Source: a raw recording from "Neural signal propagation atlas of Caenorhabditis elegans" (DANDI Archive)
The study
The authors activate single head neurons of immobilized, awake C. elegans with a cell-sized two-photon spot, usually about every 30 s, while imaging calcium across the head, and compare how activity propagates with the anatomical wiring.

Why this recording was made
It is one of many (113 wild-type-background animals, up to 40 min each) collected for the atlas; this excerpt was not chosen for what it shows and may be uneventful. Young adult, worm 12, strain AML462, with nuclear GCaMP6s (brighter when calcium rises) and the light-activated actuator GUR-3/PRDX-2 in neurons. Left: fluorescence; small spots are neuronal nuclei, much larger blobs probably not neurons. Right: change from the first 7 s, orange up, blue down, saturating at ±62%, each frame averaged with the one before. A ring marks the laser's aim from 3 s before each pulse, red during it: I3 at 7.6–8.1 s, OLQDL at 38.3–38.8 s. 119 frames, 2 volumes/s, 0–58.99 s. Maximum projections of about 25 planes hide depth; no motion or bleaching correction, so movement gives paired orange and blue edges. A flash only during a pulse may be laser artefact. Scale not recorded; the view may be rotated or mirrored.

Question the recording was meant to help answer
Does fluorescence change in the targeted neuron or in others after each pulse, and if so where, when and in which direction?

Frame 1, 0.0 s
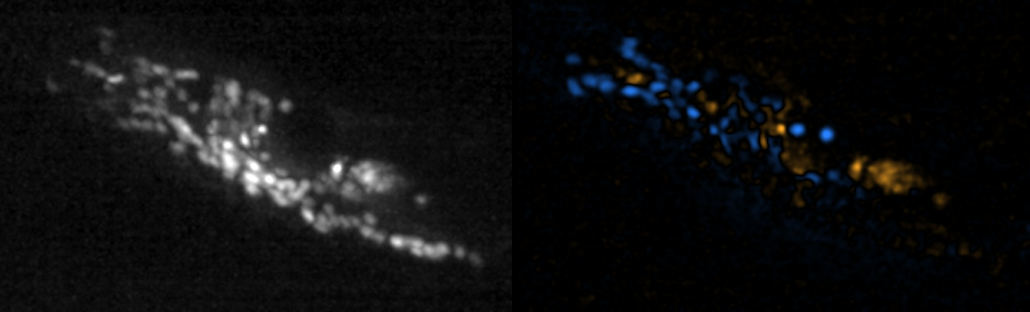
This is the head nervous system of a living, immobilized young adult *C. elegans*. Nuclear GCaMP6s reports each neuron's calcium, with some delay because calcium must reach the nucleus. The nose probably lies at the narrow end: scattered nuclei there give way to densely packed head ganglia, and a file of nuclei trails away like the retrovesicular ganglion and ventral cord. The large mottled mass behind the ganglia is probably gut or other non-neuronal tissue.

These neurons signal mostly through graded potentials, chemical synapses, gap junctions and neuropeptides. Light acting through GUR-3/PRDX-2 should depolarize one neuron and raise its calcium. The experiment asks who follows: first after I3, a pharyngeal neuron with a sensory ending in the gut lumen (PMC12087990), then after OLQDL, a nose mechanosensor whose class is gap-junctioned to the interneuron RIH (PMC3145979).

No pulse has been delivered, so everything here is unevoked. Nuclear brightness is uneven, which reflects GCaMP expression and depth as well as calcium. Anterior nuclei lie below their first-7-s average and the posterior mass above it, and two decreases behind the ganglia mark places where no distinct nucleus now sits. This first display has no earlier volume to be averaged with, so a difference in sampled depth between this sweep and the others could produce all of it. It does not show falling calcium.

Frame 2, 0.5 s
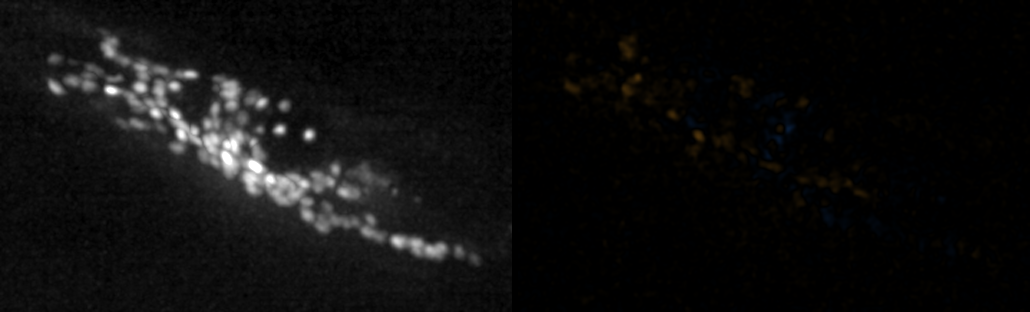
The nervous system is probably near its ordinary unstimulated state, and the large change since the first volume is unlikely to be neural. Within half a second two isolated nuclei behind the ganglia go from invisible to bright, many nose-end nuclei sharpen, and the mottled posterior mass fades, while the trailing file of nuclei stays in place. Nuclear GCaMP6s usually decays over seconds, and so many cells and a probably non-neuronal mass would not be expected to switch together this fast. More likely the two successive depth sweeps sampled different depths. Nuclei near the edge of the sampled range then appear or vanish without any change in calcium, while those well inside it, such as the trailing file, stay comparable.

Most neurons now sit close to their first-7-s average. Faint increases toward the nose and in a short row behind the ganglia, with faint decreases between, could be spontaneous activity or residual movement; one volume cannot tell. No pulse has been given.

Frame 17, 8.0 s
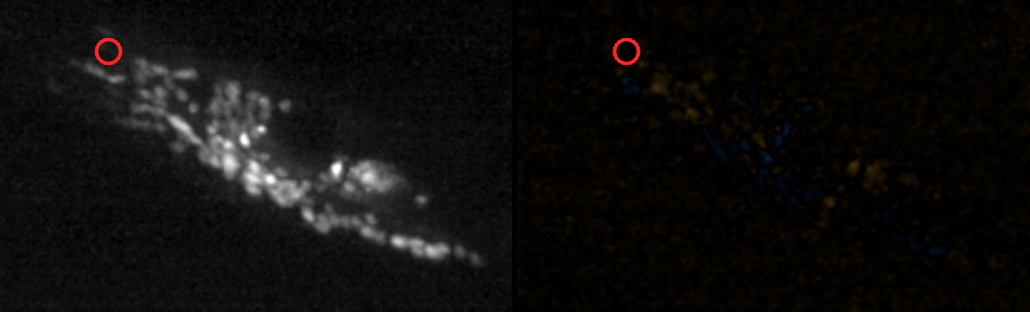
I3 is now being driven, about 0.4 s into its pulse, but no evoked response is visible in it or elsewhere. GUR-3/PRDX-2 should be depolarizing it, yet nuclear calcium may need longer to rise. The targeted nucleus shows in the half-second volumes, including 7.5 s as the pulse begins, but is almost absent from the volumes at 7.0 and 8.0 s, so its darkness now says little about its calcium. Whole-second and half-second volumes each keep one appearance, as if alternate scan directions sample different depths, so neurons that seem to vanish or stretch between them are not switching activity.

The faint increases in anterior neurons some way behind I3 were already present at 7.0 s, before the pulse, so I3 did not cause them. The trailing nuclei go from slightly above to slightly below baseline, within their earlier fluctuations. The background brightens faintly at 7.5 and 8.0 s, even where there are no neurons, so stray laser light contributes to weak increases now, including that of the probably non-neuronal posterior mass.

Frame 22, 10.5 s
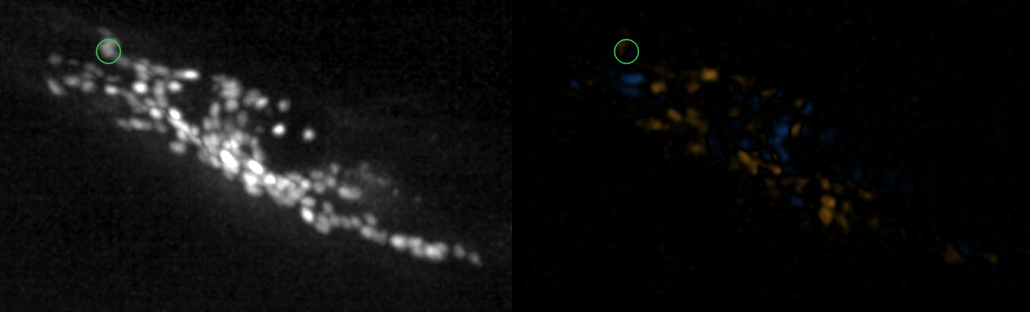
I3 shows no convincing response to its pulse. Its nucleus is visible in each half-second volume and is about a fifth above baseline at 9.5 s, but it has returned by 10.5 s, and at 0.5 s, before any light, it was nearly as bright. The faint increase displayed on it from about 9.0 to 10.0 s therefore lies within its ordinary variation. In another animal of this dataset, the targeted AWAL had roughly doubled about three seconds after a pulse of the same length, so a strong response should be visible.

A broader change begins around 10.0 s, about two seconds after the pulse ends, and is stronger at 10.5 s. Scattered anterior neurons and a band along the ganglia rise, while a spot near I3 and a mid-ganglion group lie below baseline. That group was already low during the pulse, so its decrease is not clearly evoked. The trailing neurons turn from slightly low to slightly high, and the posterior mass loses its faint excess.

Nuclei stay nearly in place, but mixed changes across so many cells could reflect a small depth movement, a spontaneous network shift or, less securely, signals spreading from I3. Whether the increases persist will help separate these.

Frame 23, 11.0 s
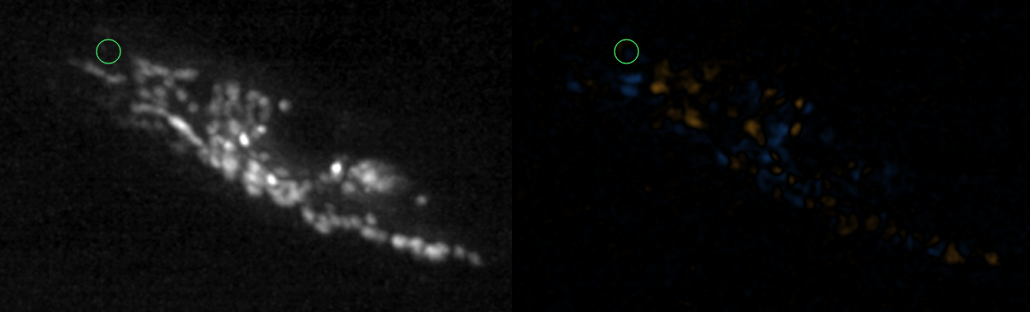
The broad rise seen at 10.5 s does not hold together, so it looks less like a signal spreading from I3. Along the ganglia, much of the band of increase has broken into small neighbouring increases and decreases, and some mid-ganglion neurons now sit below baseline. Nuclear GCaMP6s normally decays over seconds, so many neurons losing calcium together in half a second is unlikely. A slight shift in position or depth fits better.

Two patterns survive. Anterior neurons some way behind I3 remain above baseline next to a persistent decrease, and a few trailing neurons stay slightly high. The anterior increase was already present before the pulse, so at most it has strengthened. Spontaneous activity could contribute to either.

I3 shows no remaining increase. Its nucleus is missing from this volume, as in other whole-second volumes, so that absence is not falling calcium, but it had already returned to baseline at 10.5 s.

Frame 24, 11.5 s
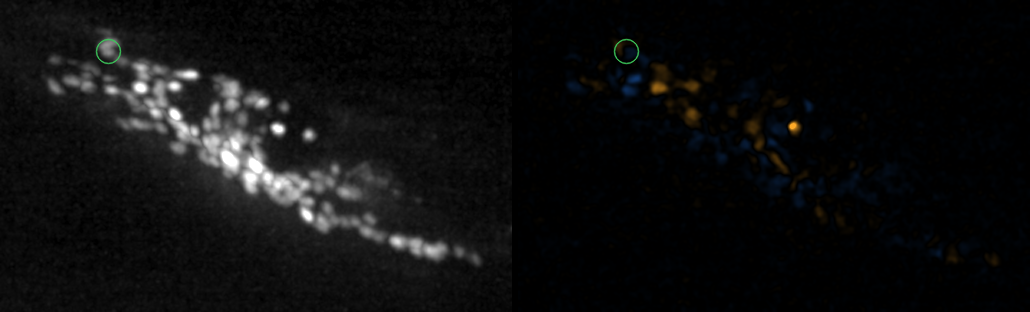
The head probably makes a brief local movement, which best explains the strongest increase so far. Of the two isolated nuclei behind the ganglia, the one nearer the nose carries a compact, strong increase, while the other stays near or slightly below baseline. The raised nucleus is stretched into two joined spots, as it also was at 5.5 s, before any pulse, so it was probably displaced during the scan. It lies slightly toward the nose, and I3 and the neuron adjoining it are displaced the same way, while the other isolated nucleus and most anterior neurons hardly move. Local deformation can therefore raise one cell and spare its neighbour; a small real rise is not excluded.

This comes roughly three seconds after I3's pulse ended, but it cannot be read as recruitment when a similar displacement preceded the light.

I3 is visible again with only faint opposite edges, as displacement would produce, rather than sustained calcium. The anterior neurons some way behind it stay raised, as before the pulse, and the mixed changes along the ganglia still look like movement.

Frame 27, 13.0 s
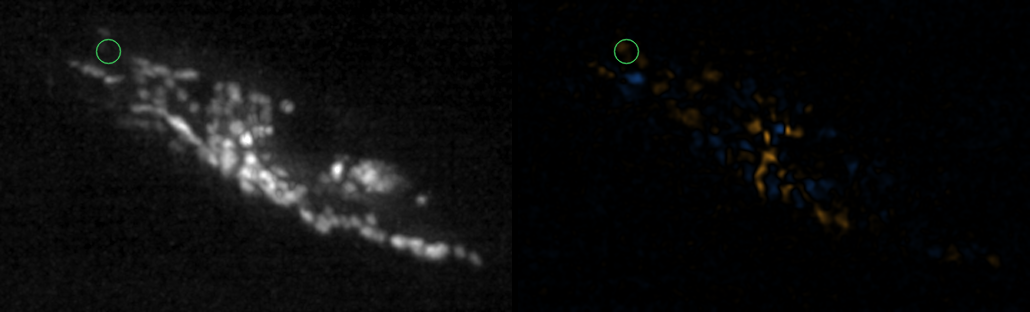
The isolated neuron behind the ganglia returns as the head settles, so it did not have a sustained calcium rise. Its strong increase persists in the display at 12.0 s but is gone by 12.5 s, when its nucleus is visible again, somewhat dimmer. Because each displayed change averages two volumes, the 11.5 s volume alone could explain most of this. Nuclear GCaMP6s should not decay that fast, and anterior neurons some way behind I3 lose part of their increase at the same time, which supports brief displacement.

A better candidate for slow activity is a small group where the ganglia narrow into the trailing file, possibly retrovesicular neurons. It stays modestly raised from 11.5 to 13.0 s in both kinds of volume, but drift or spontaneous activity could do this, and one trial cannot tie it to I3.

I3 shows only a very faint increase, no larger than its variation before the pulse. Mid-ganglion increases at 13.0 s are interleaved with decreases, and the tissue there is displaced in this volume, so they are probably movement.

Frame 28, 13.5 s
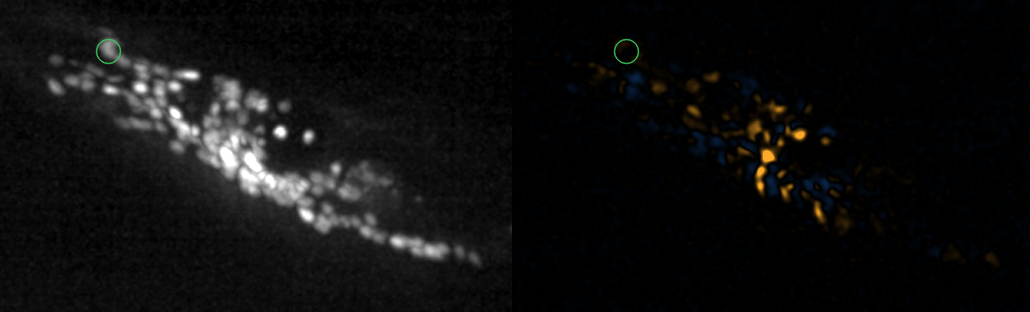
The head probably shifts slightly again, and I3 still shows no response. The I3 nucleus is clearly visible in this volume, yet it lies close to baseline.

The isolated neuron nearer the nose is bright again with a compact increase, as at 11.5 s, after dimming at 12.5 s in the same kind of volume. Nuclear calcium would not be expected to rise, clear and rise again this quickly. The other isolated neuron now carries a smaller increase beside a decrease, and both nuclei have moved sideways together by about a tenth of a nuclear width, so displacement explains them.

Two mid-ganglion increases strengthen and become more compact. They appear in both 13.0 and 13.5 s displays, so calcium activity is possible, but those displays share one volume, decreases flank them, and this tissue is displaced in both volumes. The possible retrovesicular rise persists, now also edged by decreases, which weakens it as slow activity. None of this can be tied to I3.

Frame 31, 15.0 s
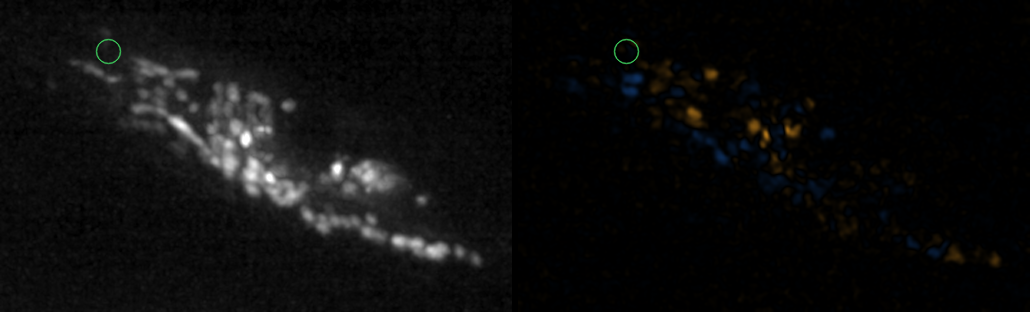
The head probably settles back after the brief shift at 13.5 s, and no neuron shows a clear new response to I3. The compact mid-ganglion increases fade by 14.5 s. Their presence at 14.0 s is explained by the display's averaging, and nuclear GCaMP6s should not clear that fast, so those neurons probably did not have calcium transients, as suggested earlier. The isolated neuron nearer the nose also loses its strong increase, which supports displacement.

Slower patterns remain. Anterior neurons behind I3 stay modestly raised beside a persistently low pair, and a strip along one edge of the anterior ganglia stays low. The possible retrovesicular rise is still faintly present, and trailing neurons show neighbouring rises and falls. Slow spontaneous activity could contribute, but a small lasting change in head position would also leave such opposite changes.

I3 stays near baseline at 14.5 s, when its nucleus is visible, so no sustained calcium rise is evident six seconds after its pulse.

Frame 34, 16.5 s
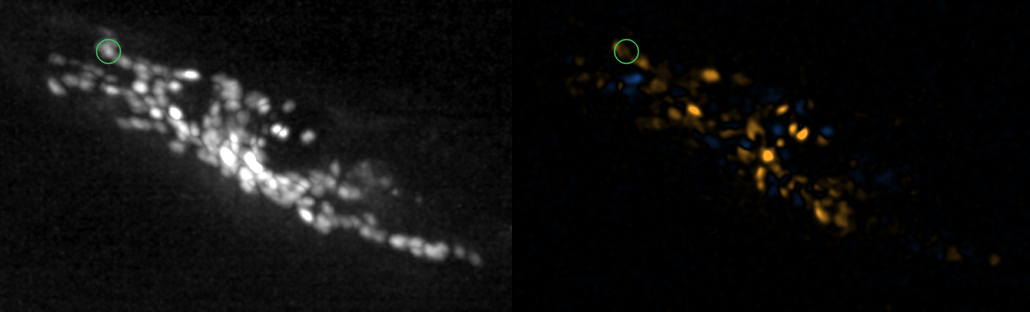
The neuron adjoining I3 on its tail-ward side may now be starting a slow calcium rise, while the head moves again and probably explains most of the broad increase around it. That neuron varied by about a fifth or less until 15.5 s; it is higher in the 16.0 s volume and about 40% above baseline at 16.5 s, in both kinds of volume. It comes about eight seconds after I3's pulse, so it is not a prompt response, and two or three volumes cannot yet separate it from movement.

Movement is clear elsewhere. The isolated neuron nearer the nose appears as two touching bright spots, and neighbouring ganglion nuclei are also split or stretched, so they were displaced during the scan. The shift seems to begin by 16.0 s, when several mid-ganglion neurons also brighten in a whole-second volume. The trailing file changes little.

The possible retrovesicular group strengthens at 16.0 and 16.5 s. Slow spontaneous calcium could contribute, but the same shift could produce it. I3 gains only a faint, edge-weighted increase, so a renewed response is unlikely.

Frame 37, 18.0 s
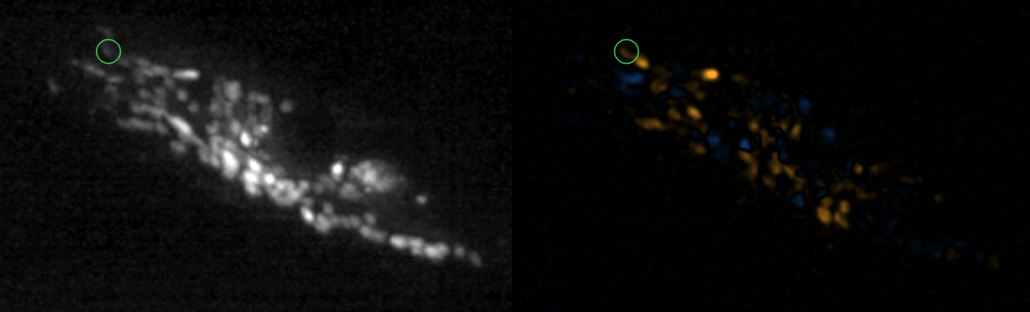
The neuron adjoining I3 keeps rising although the head has settled, which makes calcium a better explanation than movement. It is about 60% above baseline at 17.5 s and still strongly raised at 18.0 s, in both kinds of volume, while I3 beside it shows almost no increase at 17.5 s. The rise began some eight seconds after the pulse; delayed recruitment and spontaneous activity are both possible.

By 17.5 s the isolated neuron nearer the nose is a single nucleus again and its strong increase is gone, as are most of the compact mid-ganglion increases. Nuclear GCaMP6s should not clear that fast in so many cells, so those rises were probably movement. Their presence at 17.0 s reflects the display's averaging.

Two other increases outlast the shift. The possible retrovesicular group remains raised. An elongated anterior neuron farther behind I3 stays raised throughout, at a level it had largely reached by 15 s, and is strong at 18.0 s. Slow calcium activity is plausible in both, but a small lasting displacement is too, especially with decreases persisting elsewhere.

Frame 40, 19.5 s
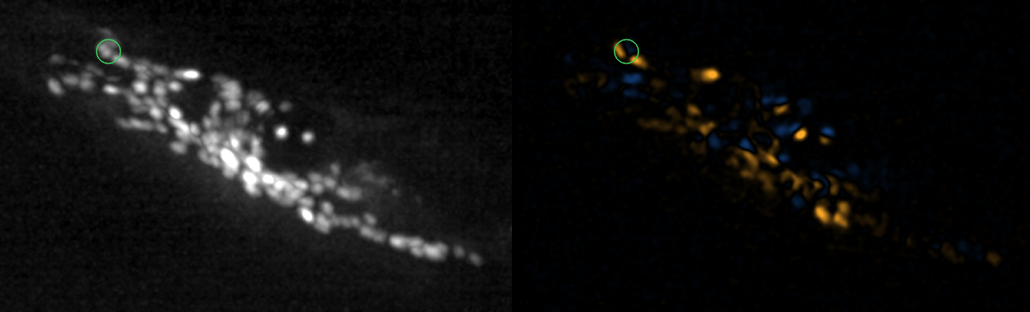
The neuron adjoining I3 remains strongly raised, the clearest slow calcium rise so far, while the head makes another slight movement. It is over 50% above baseline at 19.5 s and was high in every volume since 16.0 s, through displaced and settled periods alike. The possible retrovesicular neurons and the elongated anterior neuron also stay raised from 18.0 to 19.5 s, with no obvious matching decrease beside the latter. Slow spontaneous activity fits all three, although lasting displacement or drift is not excluded for the last two.

The movement appears at 19.5 s. I3 gains an increase on its nose-facing side and a decrease on the other, so its nucleus probably slid toward the nose rather than gaining calcium; at 18.5 s it was close to baseline. The neuron adjoining it slides the same way, so both may sit on the pharynx. The isolated neuron nearer the nose moves slightly the other way, while most anterior neurons hardly move. Tissue is therefore deforming locally rather than shifting as one piece, and a contraction of the pharynx, which houses I3, is a plausible cause.

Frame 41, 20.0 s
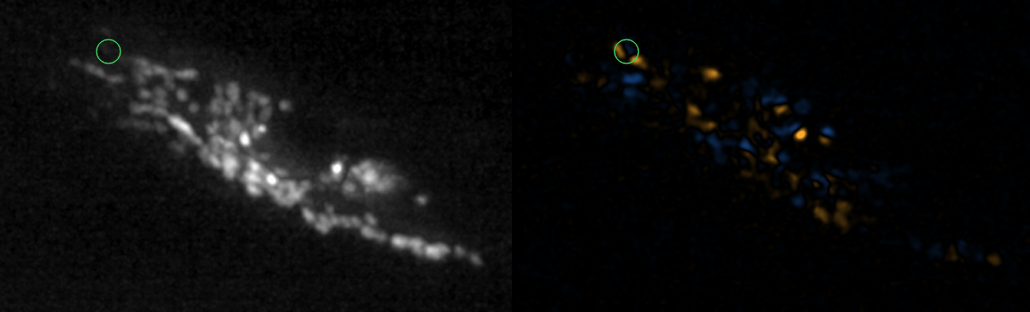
The neuron adjoining I3 stays above baseline, but no other neuron shows a convincing new calcium response. Much of the broad rise along the ganglia at 19.5 s has faded half a second later. So many neurons would not be expected to clear nuclear calcium together this fast, so slight movement or a change in sampled depth fits better. Dimmer, rearranged nuclei in this volume again reflect the alternating depth sampling, not neurons switching off.

The possible retrovesicular group and the elongated anterior neuron remain raised, but both increases are weaker and the anterior one is smaller. That slightly weakens the case for steady calcium activity, although one volume does not rule out a slow rise. Several trailing neurons dip just below baseline while the last stays slightly high.

I3 is nearly absent from this volume, so the opposite edges still displayed there are largely carried over from 19.5 s by averaging. The isolated neuron's persistent increase is probably carried over in the same way. Neither indicates renewed activity twelve seconds after the pulse.

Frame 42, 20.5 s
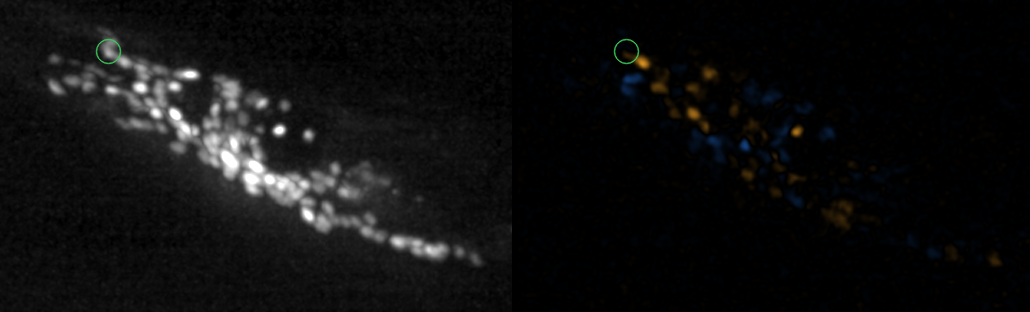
The neuron adjoining I3 is now about 90% above baseline, still climbing, while I3 itself shows no renewed activity twelve seconds after its pulse. The neighbour was near baseline before the pulse and for some seven seconds after it, so this is a new, slow rise rather than a standing offset. It rests beside a persistent decrease in other nuclei, but that decrease began earlier and does not grow with it, so simple displacement between them is unlikely. Its lag of about eight seconds after the light permits delayed recruitment by I3, though spontaneous activity is equally possible after one trial.

I3 is visible again but nearly matches baseline, and the opposite edges of 19.5 s are gone, so it probably slid toward the nose briefly and returned. The isolated neuron nearer the nose also loses much of its displaced edge. The many anterior neurons that brighten and sharpen since 20.0 s do so because this scan direction samples their depth, not because calcium rose.

The possible retrovesicular group stays raised, so slow spontaneous calcium remains plausible there. The elongated anterior neuron is also still raised.

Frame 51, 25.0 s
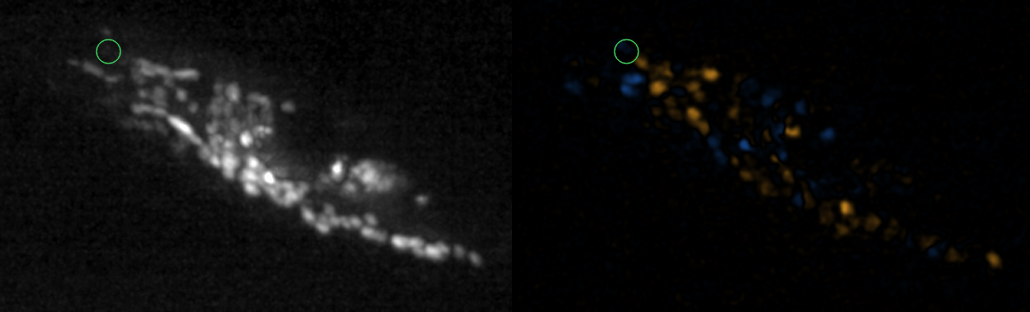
The neuron adjoining I3 reaches about twice its baseline signal at 22.5 to 23.5 s and begins to decline by 24.5 s. A rise and fall over many seconds, in both kinds of volume and with I3 near baseline, fits a real nuclear calcium transient. Its onset, about eight seconds after I3's pulse, makes it a possible delayed follower, but one trial cannot separate that from spontaneous activity.

Head movements continue. At 21.5 s both isolated nuclei are displaced and I3 gains a small nose-side increase. All of this is largely gone by 22.5 s, too fast for nuclear calcium to decay, so it repeats the 19.5 s displacement.

The possible retrovesicular signal changes owner. The broad increase at 21.0 s, centred on a brighter neuron at the head of the file, fades by 23.0 s, while a separate, smaller neuron beside it jumps from about 50% to 90% above baseline between 23.5 and 24.5 s and forms the compact spot at 25.0 s. Slow activity in that cell is plausible. The last trailing neuron, slowly climbing, is also stronger by 25.0 s. The elongated anterior neuron holds a fairly steady excess in the scan direction that samples it best.

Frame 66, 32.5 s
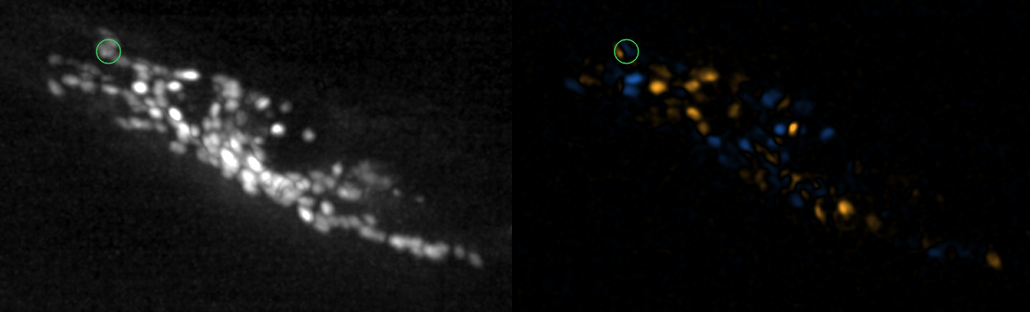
Two neurons now move in opposite directions: the one adjoining I3 ends its rise, while a possible retrovesicular neuron sustains one. The first falls from about 75% above baseline at 26.5 s to about 20% by 30 s and reaches baseline by 32.5 s, a decline slow enough for nuclear calcium. The second, after a modest climb from about 15 s and its step near 24.5 s, holds near twice its baseline from 27.5 to 32.5 s in most volumes. Its slow onset makes a direct response to I3 unlikely, and spontaneous calcium fits best, with drift not excluded. The last trailing neuron also stays raised, by about half, though several neurons before it sit slightly low.

Many mid-ganglion neurons dip below baseline at 29.0 s and largely recover by 30.0 s. The dip appears in the whole-second volumes but not in the half-second ones between them, so it is a brief change in sampled depth rather than coordinated inhibition. At 32.5 s the isolated neuron nearer the nose is strongly raised again while I3 slides toward the nose, repeating the earlier displacement. These standing increases predate OLQDL's pulse and should not be credited to it.

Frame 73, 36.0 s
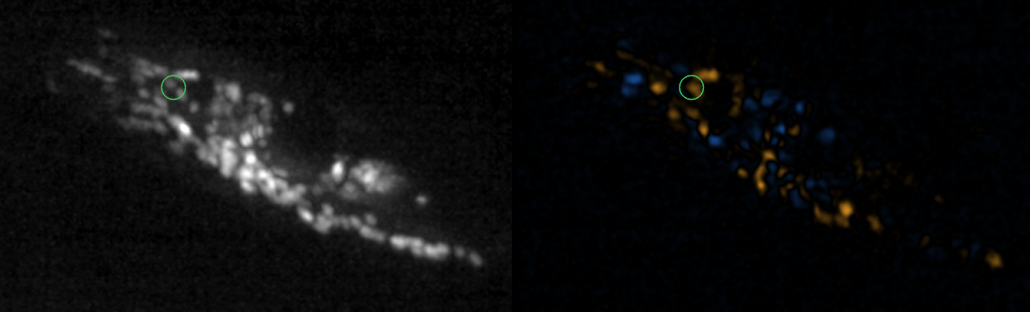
OLQDL becomes the next target at 35.5 s, but no light has reached it yet, and it already sits modestly above its early baseline. Any response after its pulse must therefore be judged against this raised level, which could be slow spontaneous calcium or a lasting change in position. Its apparent dimming at 36.0 s is the alternating depth sampling, since it is bright in half-second volumes and faint in whole-second ones.

The isolated neuron nearer the nose is back near baseline by 33.5 s, again too fast for nuclear calcium, so its rise at 32.5 s was probably displacement. Another movement begins around 35.5 s: I3 looks stretched, some mid-ganglion nuclei look split by 36.0 s, and increases appear at the nose and among mid-ganglion decreases. Renewed I3 activity is not needed to explain this.

The possible retrovesicular neuron and the last trailing neuron stay raised through both settled and moving periods, which keeps slow spontaneous activity plausible, with drift not excluded.

